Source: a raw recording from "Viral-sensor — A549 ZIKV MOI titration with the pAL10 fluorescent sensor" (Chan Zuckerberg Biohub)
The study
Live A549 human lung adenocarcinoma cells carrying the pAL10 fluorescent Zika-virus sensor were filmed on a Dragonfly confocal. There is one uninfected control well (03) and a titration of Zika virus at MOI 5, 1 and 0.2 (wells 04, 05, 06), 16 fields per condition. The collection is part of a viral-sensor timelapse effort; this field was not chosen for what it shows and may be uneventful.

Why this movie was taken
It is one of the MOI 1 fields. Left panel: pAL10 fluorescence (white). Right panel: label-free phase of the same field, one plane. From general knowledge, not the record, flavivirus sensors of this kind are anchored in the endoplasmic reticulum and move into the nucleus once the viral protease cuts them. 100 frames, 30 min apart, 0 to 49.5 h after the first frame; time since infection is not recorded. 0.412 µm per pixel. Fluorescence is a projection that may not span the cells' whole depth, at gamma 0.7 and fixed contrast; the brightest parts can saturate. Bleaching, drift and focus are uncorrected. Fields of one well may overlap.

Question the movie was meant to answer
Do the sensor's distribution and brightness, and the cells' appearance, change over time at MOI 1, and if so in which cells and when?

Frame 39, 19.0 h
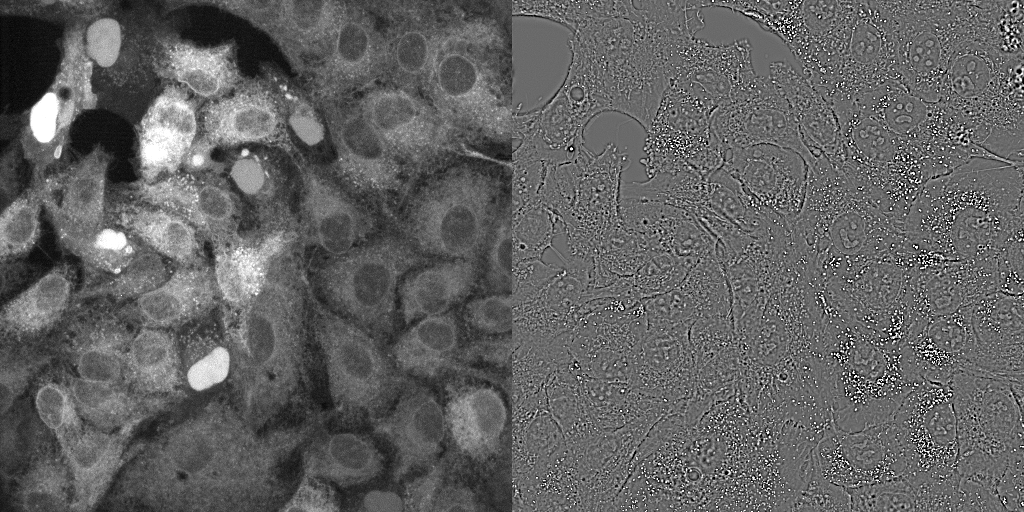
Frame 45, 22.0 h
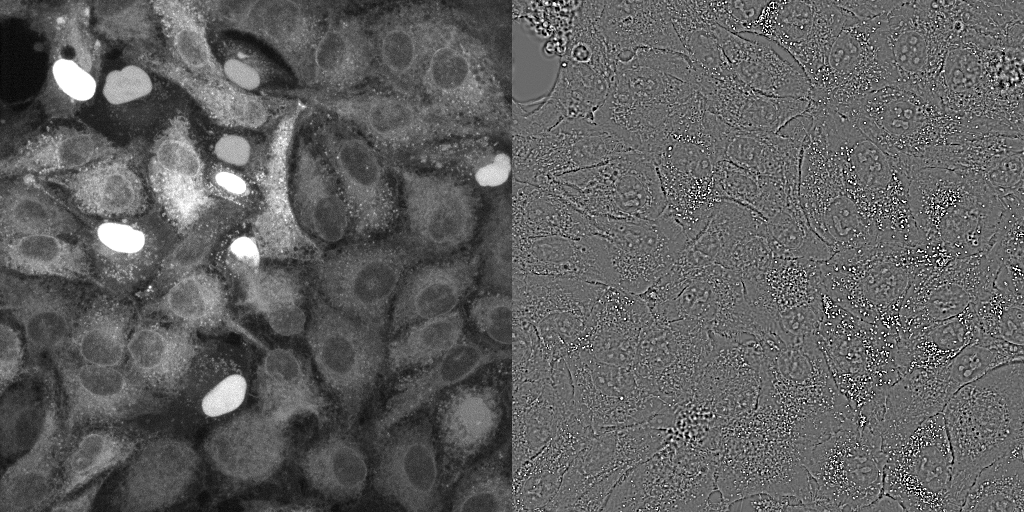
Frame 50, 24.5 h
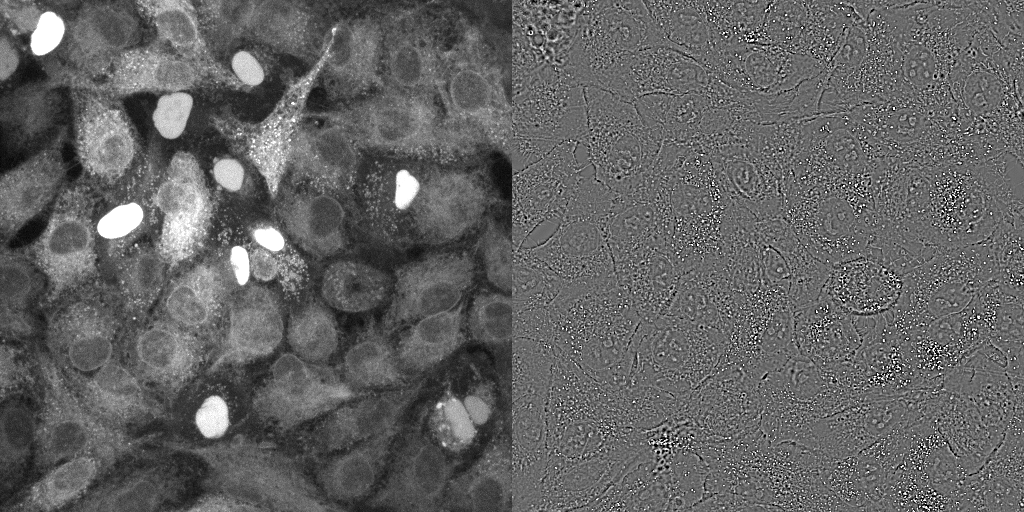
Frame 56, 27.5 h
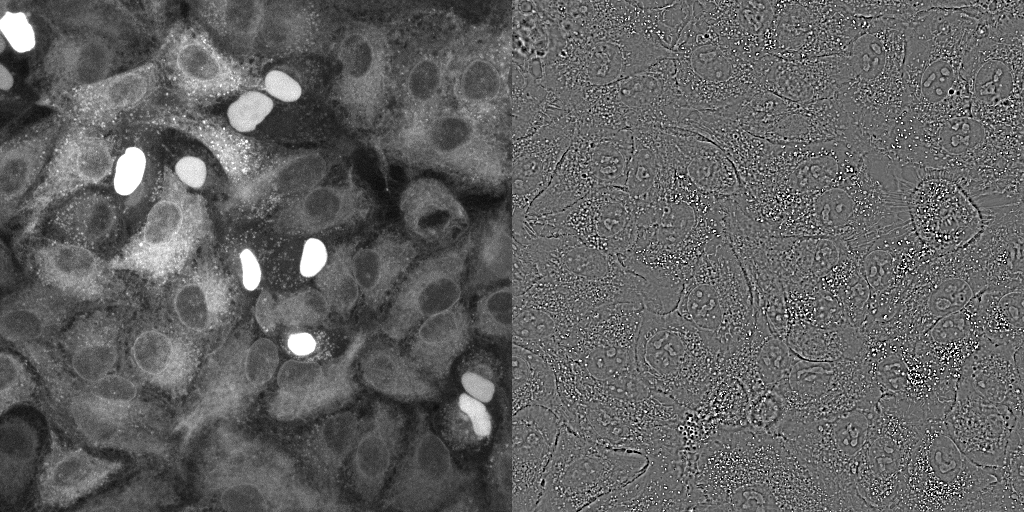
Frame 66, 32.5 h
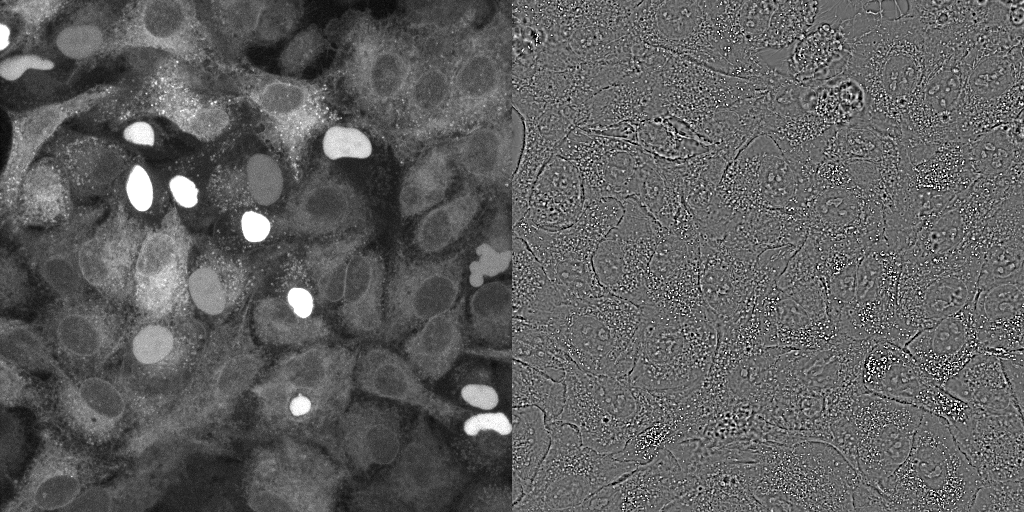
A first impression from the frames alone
Protease-positive cells divide and both daughters are positive again within about an hour. Three responders with filled nuclei before mitosis round or disperse their signal, and two filled daughter nuclei then appear. Uncleaved cells in the same field give rimmed, darker daughters. Viral activity therefore does not block the cell cycle here, and positive cells can multiply by inheritance as well as by new infection. Counting positive nuclei would overstate spread. The daughters' signal may be re-imported old fragment, not fresh cleavage.

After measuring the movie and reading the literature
Zika-sensor-positive cells can divide into two positive cells
In five of eight cells found to release a nuclear Zika-protease signal into the whole cell, division followed and both daughter nuclei filled again within about two hours, while in the other three the cell rounded up with no daughters seen.

Three tests the stronger claims need could not be run: staining daughters for NS3 or viral RNA, blocking the protease around mitosis, and comparing division rates of positive and negative cells. The signal budget meant to separate re-imported fragment from new cleavage was inconclusive. What remains is whether a cell whose sensor has already been cut can divide.

Some can. Eight filled nuclei were found to disperse through the cell in four MOI 1 fields of one well. Five were followed by two positive nuclei and three were not. In the clearest case a dim, unsaturated nucleus (frame 74) disperses (75-76), two rounded cells separate (77), and both daughter nuclei are filled at 79. The lower-right cell does the same from 45 to 49, with a chromosome shadow, though its nucleus had only begun to brighten. The central cell has a one-frame gap. Field 001003 adds one clear event at 55-60 and a weaker one at the edge near 84-92.

Two uncleaved divisions followed in the same fields both gave dark, rimmed daughters. Envelope breakdown alone therefore did not fill nuclei in these cells.

Re-import of released fragment is the likeliest source of the first refilling but is not demonstrated. In the dim case daughter nuclei together hold about 625 units at frame 82; the mother reads 318 to 499 by one outline and 551 to 733 by another. The later rise to about 914 at frame 90 is suggestive of continued cleavage, yet the mother was already brightening and projection and shape affect the sums.

Three results go against a general statement. A main-movie responder dispersed at 52 and rounded with no daughters seen. Cells in fields 003002 and 000001 dispersed at 66, rounded and ended as bright remnants or fragments. These may be dying cells or failed mitoses, and a limited projection could hide a daughter. Projection cannot create the separating cells seen in phase.

The uninfected field showed no bright filled nuclei in the frames viewed; the MOI 0.2 field had too few to test.

No paper accompanies the record. The nearest work opened is live imaging of Zika-infected neural progenitor cultures, with both completed and faulty divisions (PMC5180086). A dengue reporter of like design was filmed without division in the passages read (PMC9640912). What is left as new is small: a protease-released signal seen passing into both sisters in a few A549 cells, a reminder that positive nuclei need not be separate infections. How often this happens was not measured.

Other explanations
Second nucleus migrated in: excluded where separation is seen (events 2, 3, other3 55-60); ~5% in event 1.
Nuclear leak in a dying cell: does not explain the pairs; it, or arrested mitosis, is the better reading of the 3 failures. No DNA marker, so not separable.
Envelope breakdown alone fills nuclei: against it, 2 of 2 uncleaved divisions.
Fresh cleavage does much of the first refilling: ~20% in event 3, larger in event 2, which was only just switching; the intensity budget cannot exclude it.
Projection, saturation or gamma: cannot make phase rounding and two separating cells, but can hide a daughter outside the imaged depth, so it may have made the gap in event 1 and may hide daughters in the 3 failures. It also biases summed intensity as nuclei change shape. No excerpting is involved, since consecutive frames were viewed for each event.

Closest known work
PMC5180086 (opened by passages), nearest: live H2B-mCherry imaging of Zika-infected neural progenitor cultures, with divisions, more abnormal mitoses than mock, mitotic catastrophe and death of progeny. Same virus and both outcomes; differs in cell type and in labelling chromatin, not viral protease.
PMC9640912 (opened by passages): FlavER, an ER-anchored, protease-released nuclear reporter in dengue-infected U2OS cells filmed for 20 h. Same sensor design; no division of positive cells in the passages returned.
PMC6146703 (abstract only): adenovirus genomes shared between daughters; a DNA virus.
Left as new: a protease-released signal followed from a positive mother into both daughters in a few A549 cells.

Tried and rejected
Automatic one-to-two detector: unreliable. It missed the central event and other3 55-60, gave false pairs, and made 111 detections in the uninfected field; its counts are not used.
Fixed-threshold sums often merged neighbours. Half-maximum tracking also wavers: event 3 daughter A fell from 482 (90) to 397 (98), and event 2 daughters summed 444 (49), 1083 (54), 975 (56), 1193 (58), 930 (60), against a mother outline of 260-391 at 44-45 (580-625 at 42-43 with cytoplasm). Outlines at 79 and 81 caught saturated pixels (16% and 7%).
Not run: division rate of positive, negative and uninfected cells; whole-cell signal budget; exhaustive viewing of every frame.

